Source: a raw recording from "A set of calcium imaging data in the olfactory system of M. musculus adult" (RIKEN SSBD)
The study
In vivo two-photon GCaMP imaging of sensory neurons in the olfactory epithelium, their axon terminals in olfactory bulb glomeruli, and mitral/tufted cells, comparing activity during nasal airflow (natural breathing, artificial sniffing or continuous flow) and during odors.

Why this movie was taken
It is one trial of a series on mechanosensory (airflow) responses; it was not selected for its content and may be uneventful. It shows olfactory sensory neuron cell bodies in the epithelium of a living mouse; the site and an unnamed odor are inferred from the folder name 'OE_odor'. The GCaMP variant is not recorded. Artificial sniffing is inferred at one cycle per 0.6 s. Stimulus times are not recorded; odor onset near 49 s is only inferred from other trials of the series. Both panels show the same 509 x 24 µm strip (0.66 µm per pixel, enlarged 3x). Top: fluorescence in gray. Bottom: dF/F against the 42-47 s mean, blurred by 3 µm: black no change; red, yellow, white increasing; blue, cyan decreasing. There are 282 frames, 0.106 s apart, each the mean of 3 scans, covering 30.0-59.8 s of a 60 s recording. No motion or bleaching correction; airflow may move the tissue.

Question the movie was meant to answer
Does calcium in individual sensory neuron cell bodies change during artificial sniffing and around the inferred odor period, and if so, when and in which cells?

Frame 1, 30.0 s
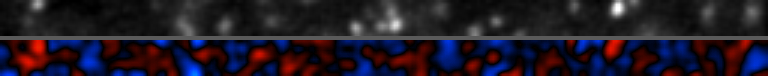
The cells are olfactory sensory neurons, filmed as cell bodies in the living mouse's epithelium. Each normally expresses one odorant receptor, sends a dendrite with cilia into the nasal mucus and an axon to a glomerulus. From other work, receptor activation raises cAMP through Golf and adenylyl cyclase 3, opening CNG channels; calcium-activated chloride efflux adds depolarization. Spikes then open voltage-gated calcium channels, so somatic GCaMP mostly reports firing, smoothed by slow calcium clearance and indicator kinetics. Some of these neurons also respond to airflow pressure, apparently through the same cAMP cascade, so the trial asks which cells follow artificial sniffing and which change around an odor inferred near 49 s.

At this moment no neuron stands out as strongly active. Scattered somata differ in brightness, which may reflect indicator level, focal depth or resting calcium rather than firing. Relative to the later 42–47 s reference, weak increases and decreases are intermixed, including over dark tissue between cells, as photon noise or slight motion would produce. A soma-sized weak increase lies close to one visible cell, but one frame cannot separate it from this background. The mixed signs also argue against a large tissue-wide calcium difference between now and the reference period.

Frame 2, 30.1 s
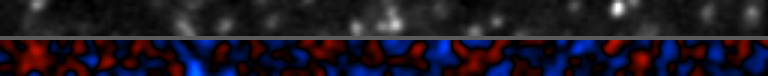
No sensory neuron visibly starts or stops responding over this 0.1 s, about one-sixth of the inferred sniff cycle. The same somata keep nearly the same brightness, while many weak increases and decreases swap sign or shift, including over dim tissue with no distinct cell. Somatic calcium is cleared, and GCaMP releases it, typically over hundreds of milliseconds or longer, so reversals this fast fit photon noise or small tissue movement better than firing.

Two weak differences last through both frames: an increase beside the visible cell near one end of the strip, now fainter, and a decrease beside a soma about a quarter of the way along from that end. Either could be a slow difference in calcium from the 42–47 s reference, but a slight shift of a cell edge since then would look the same. Two frames cannot show whether any cell follows the airflow.

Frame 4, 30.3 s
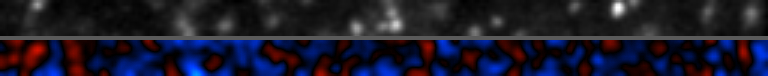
No sensory neuron shows a clear calcium transient over these 0.2 s, about a third of the inferred sniff cycle. The distinct somata stay about equally bright, and most weak changes beside them again reverse or move within a frame.

The decrease beside the soma a quarter of the way along has now lasted through every frame so far, so photon noise alone is an unlikely cause. That neuron may hold less calcium now than at 42–47 s, which would mean its activity rises later, but a small displacement or focus difference of this elongated soma remains equally plausible. The weaker increase at the cell near the end also persists, though its outline keeps changing.

By 30.3 s weak decreases have spread through dim tissue around and beyond the quarter-way soma. With no distinct cell dimming there, this is probably noise or slight tissue movement, perhaps from airflow, rather than many neurons falling silent together.

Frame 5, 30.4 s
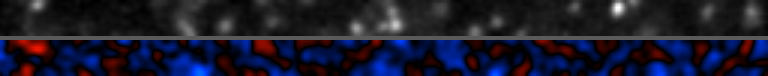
No sensory neuron begins a convincing calcium transient in this 0.1 s. The largest swing is next to the upper, dimmer soma of the mid-strip cluster, at the strip's edge, where a weak increase becomes a weak decrease while the somata below keep their brightness. A soma would need to clear calcium, and GCaMP to release it, unusually fast to produce that reversal. Photon noise, or a small tissue shift at a cell boundary, is more likely.

The two slower differences continue: the decrease beside the quarter-way soma remains, and the increase at the cell near the end is again compact and a little stronger. Their persistence over about 0.4 s still fits either a resting calcium level unlike that at 42–47 s or a small displacement since. The record now covers about two-thirds of an inferred sniff cycle, and no soma has risen and fallen with it, but a full cycle has not yet passed.

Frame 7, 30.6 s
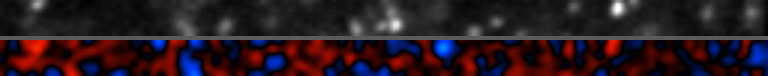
No individual sensory neuron starts a convincing calcium transient, but the whole strip changes together. Weak decreases dominate through 30.5 s, then weak increases spread across most of it by 30.6 s, including dim tissue without distinct cells. The brightest somata do brighten, by roughly a tenth, but the tissue between them changes proportionally at least as much. Calcium entry into many neurons at once should instead be concentrated in somata. A small focus shift, perhaps from airflow, or a fluctuation in illumination or detection is more likely. Two dim somata, one beyond the mid-strip cluster and one between it and the quarter-way soma, fade against this rise. Calcium clearance would rarely be so fast, so a focus shift is the better guess for them too.

The quarter-way soma keeps its decrease despite the brighter surroundings, so its difference from 42–47 s is local, though displacement still fits. The increase near the end also persists. About one inferred sniff cycle has now passed with no evident sniff-locked soma; a recurrence of the strip-wide shift every 0.6 s would favour airflow-driven movement.

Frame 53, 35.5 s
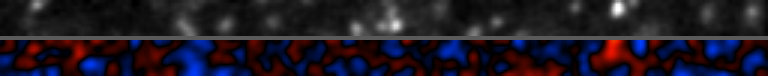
No sensory neuron has moved to a clearly different calcium level in these five seconds, and the same somata keep similar brightness. What repeats now looks mostly like tissue movement, probably driven by airflow. The brightest soma has a weak increase along one flank that fades by 35.1–35.3 s and returns by 35.5 s, paired with a decrease on the opposite flank. A calcium rise should fill the soma and decay more slowly, whereas a small sideways displacement produces this pairing; the whole strip does slide by about 0.4 µm and back in step with it.

The quarter-way soma's decrease weakens for a moment around 35.2 s and then returns. It averages about 9% now against 13% at the start, and the sideways slide accounts for only a small part of it. Slow focus drift or a slow change in resting calcium therefore both remain possible. Across the strip, increases dominate at 34.9 s, decreases from 35.0 to 35.3 s, then both mix. This fits the inferred 0.6 s sniff, though one cycle cannot establish the rhythm. A small sniff-locked calcium signal could still be hidden beneath this movement.

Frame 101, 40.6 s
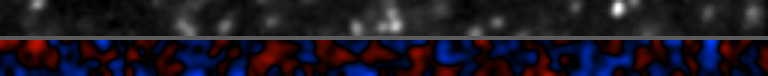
No sensory neuron has settled at a clearly new calcium level since 35.5 s: the same somata keep nearly the same brightness, with no convincing transient around this latest inferred sniff. The brightest soma's flank increase is absent throughout 40.0–40.6 s, so it was transient, and displacement still explains it best. The quarter-way soma's decrease is fainter but still present, as expected if its focus is drifting toward its 42–47 s state.

The neuron near the end is the best candidate for a real difference, since its weak increase keeps returning over or beside the soma. Its strength flickers within a frame, so slightly higher resting calcium, displacement and bleaching before the reference period all remain possible.

Strip-wide increases at 40.0 s give way to mostly decreases by 40.1 s, with increases partly back at 40.6 s. Over the ten seconds so far the epithelium slides sideways, by a fraction of a micrometre, about every 0.60 s, which fits airflow from artificial sniffing moving the tissue. A second rhythm, near 0.7 s, rides on top, perhaps the animal's own breathing. The two drift in and out of step, so single strip-wide peaks need not fall exactly 0.6 s apart.

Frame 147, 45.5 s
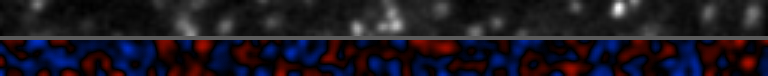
The sensory neurons are still at a steady baseline: somata keep their brightness from 40.6 s, and none shows a convincing transient during this inferred sniff. The slower local differences, the increase near the end and the decrease at the quarter-way soma, no longer stand out consistently. These frames lie within the 42–47 s reference, so that convergence is partly built in and cannot show that either neuron changed its calcium.

A rise and fall locked to each sniff would survive this averaging. Instead, decreases dominate the strip at 44.8 s, increases spread through somata and dim tissue alike at 45.1–45.3 s, and both mix by 45.5 s. Tissue movement or detection fluctuation remains likelier than shared firing. The dim soma beyond the mid-strip cluster looks clearer than at 40.6 s, but it also varies within this cycle, so a focus shift is the better guess. Any sniff-driven somatic signal is below this flicker, leaving a quiet baseline before the inferred odor.

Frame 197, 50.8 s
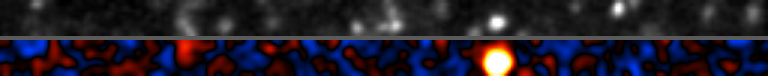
Two sensory neurons have probably left baseline together, the first convincing responses in this trial. The stronger is a small dim soma between the mid-strip cluster and the brightest cell. Its calcium starts to rise near 48.5 s, doubles its fluorescence by about 49.1 s and stands near +265% at 50.8 s, still climbing. The whole soma fills while its neighbours hold steady, which displacement would not explain. The second signal, at the upper end of the elongated quarter-way soma, is soma-sized, starts within about 0.2 s of the first, reaches roughly +40% near 49.7 s and has begun to fall. The elongated body below barely changes, so this is either a dimmer overlapping neuron or that cell's upper process.

Shared timing fits the inferred odor onset near 49 s. Both rise at the same moment in sibling trials of this field, so a stimulus is likelier than spontaneous firing. Probably their receptors bind the odor and cAMP-driven spiking lets calcium in. Few responders among about fifteen somata fits one receptor per neuron.

The strong signal shows no sniff-locked dip through 50.8 s, though slow GCaMP decay could hide one. A weak extension from its soma may be dendrite, axon or out-of-focus light. The near-end cell's decrease was already present before 48.5 s, which favours slow drift.

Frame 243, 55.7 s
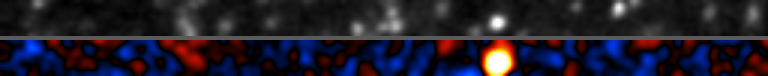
The responding sensory neuron reaches its highest calcium near 52 s, about +290%, and then begins to lose it: by 55.7 s it stands near +240%, having given up about a sixth of its peak without any return to baseline. A climb lasting over three seconds, some six inferred sniffs, suggests that calcium entry outpaced clearance across several inhalations. Continued odor-driven firing with partial adaptation would fit the turn: in other work, calcium–calmodulin desensitizes the CNG channels while exchangers extrude calcium [PMC3352878]. Slow clearance after the odor ended could look similar, since odor offset is unknown.

The second responder, at the upper end of the quarter-way soma, behaves differently. It falls from about +32% to +16% across this interval, half its level, while the strong cell loses little. A lower-affinity receptor, stronger adaptation or faster clearance could each make a response this brief. No other distinct soma has clearly joined, so the response remains selective.

Across this inferred sniff the strong cell shows no clear dip, while the weak strip-wide increase at 55.2 s again includes dim tissue, favouring movement or detection fluctuation. The near-end cell's decrease persists but flickers between frames, so slow displacement or focus drift still explains it better than inhibition.

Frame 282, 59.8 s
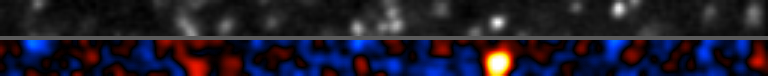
The strongly responding neuron keeps giving up its calcium, from about +240% at 55.7 s to about +165% by 59.8 s, a little over half of its peak. It remains far above baseline more than eleven seconds after its rise began. GCaMP's own decay usually takes no more than a few seconds, and in other work the epithelium's field response to a brief odor pulse recovers with a time constant below a second [PMC3352878]. Calcium entry therefore probably continued for much of that time, waning through adaptation or odor removal. Unusually slow extrusion is also possible.

The weaker responder, at the upper end of the quarter-way soma, has already lost most of its rise and now sits near +15%, part of which may be drift. The elongated body below it shows a weak increase of several percent that continues a slow upward trend begun well before the odor, so focus drift fits it better than a response. One soma in the mid-strip cluster pairs an increase below with a decrease above, as a small shift would. The strip-wide increase at 59.4–59.5 s again includes dim tissue, and the strong cell shows no clear sniff-locked dip.

One cell therefore responds strongly and one weakly, probably to odor, and none clearly follows airflow.

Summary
Each olfactory sensory neuron normally expresses one odorant receptor. In other work, receptor activation raises cAMP, opens CNG and chloride channels and drives spikes, which bring calcium into the soma. From 30 s to about 48.4 s the neurons in this strip kept a quiet baseline. The tissue slid sideways by a fraction of a micrometre every 0.60 s, and brightness flickered with it through somata and dim tissue alike, as airflow-driven movement would produce.

Near 48.5 s one dim soma, between the mid-strip cluster and the brightest cell, began a strong rise. It doubled its fluorescence by about 49.1 s, peaked near +290% at about 52 s and fell to about +165% by 59.8 s, without returning to baseline between. A second, soma-sized signal at the upper end of the elongated quarter-way soma started within about 0.2 s, peaked near +40% at 49.7 s and had halved by about 55 s. A dim patch beside the mid-strip cluster may be a third responder, but it is close to noise here.

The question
The movie answers partly. Around the inferred odor, yes: one soma responded strongly and one cell or process weakly, both from about 48.5–48.7 s. The start slightly precedes the inferred 49 s, which is itself approximate. The same two sites rose at the same time in three sibling trials of this field, so a repeated stimulus, probably the odor, is far likelier than spontaneous firing.

For artificial sniffing, no cell followed each cycle beyond what tissue movement and strip-wide brightness explain. In the strong responder's 18 s baseline, a locked signal above roughly 3% should have shown. In other work, airflow drives responses in about half of glomeruli [PMC13116878], so this small sample may lack sensitive cells, or sensitive cells may respond too weakly or too steadily to be seen. If airflow ran throughout, a steady airflow-driven calcium level would be invisible without a no-flow period.

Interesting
1. The strong responder climbed for over three seconds, about six inferred sniffs, taking roughly two seconds to go from 10 to 90% of its peak. Calcium may accumulate over successive inhalations, though slow GCaMP or continuous odor delivery would look similar. Confidence: high for the speed, low for the cause. Test: record respiration and odor valve times, and vary sniff rate.

2. The two responders share an onset but not a time course: the weak one peaked within about a second and faded, while the strong one kept more than half its peak for over ten seconds. Receptor affinity, adaptation or calcium clearance could differ between them. Confidence: high for the difference, which recurs in sibling trials, low for mechanism. Test: vary odor concentration and duration, and compare decay after brief stimulation.

3. The weak response overlaps the quarter-way soma, whose own body changed only through a slow trend begun long before the odor. It could be a dim neighbour, an out-of-focus neuron or that cell's dendrite. Confidence in a response: high; in its identity: low. Test: take a volume stack and add a calcium-insensitive red marker.

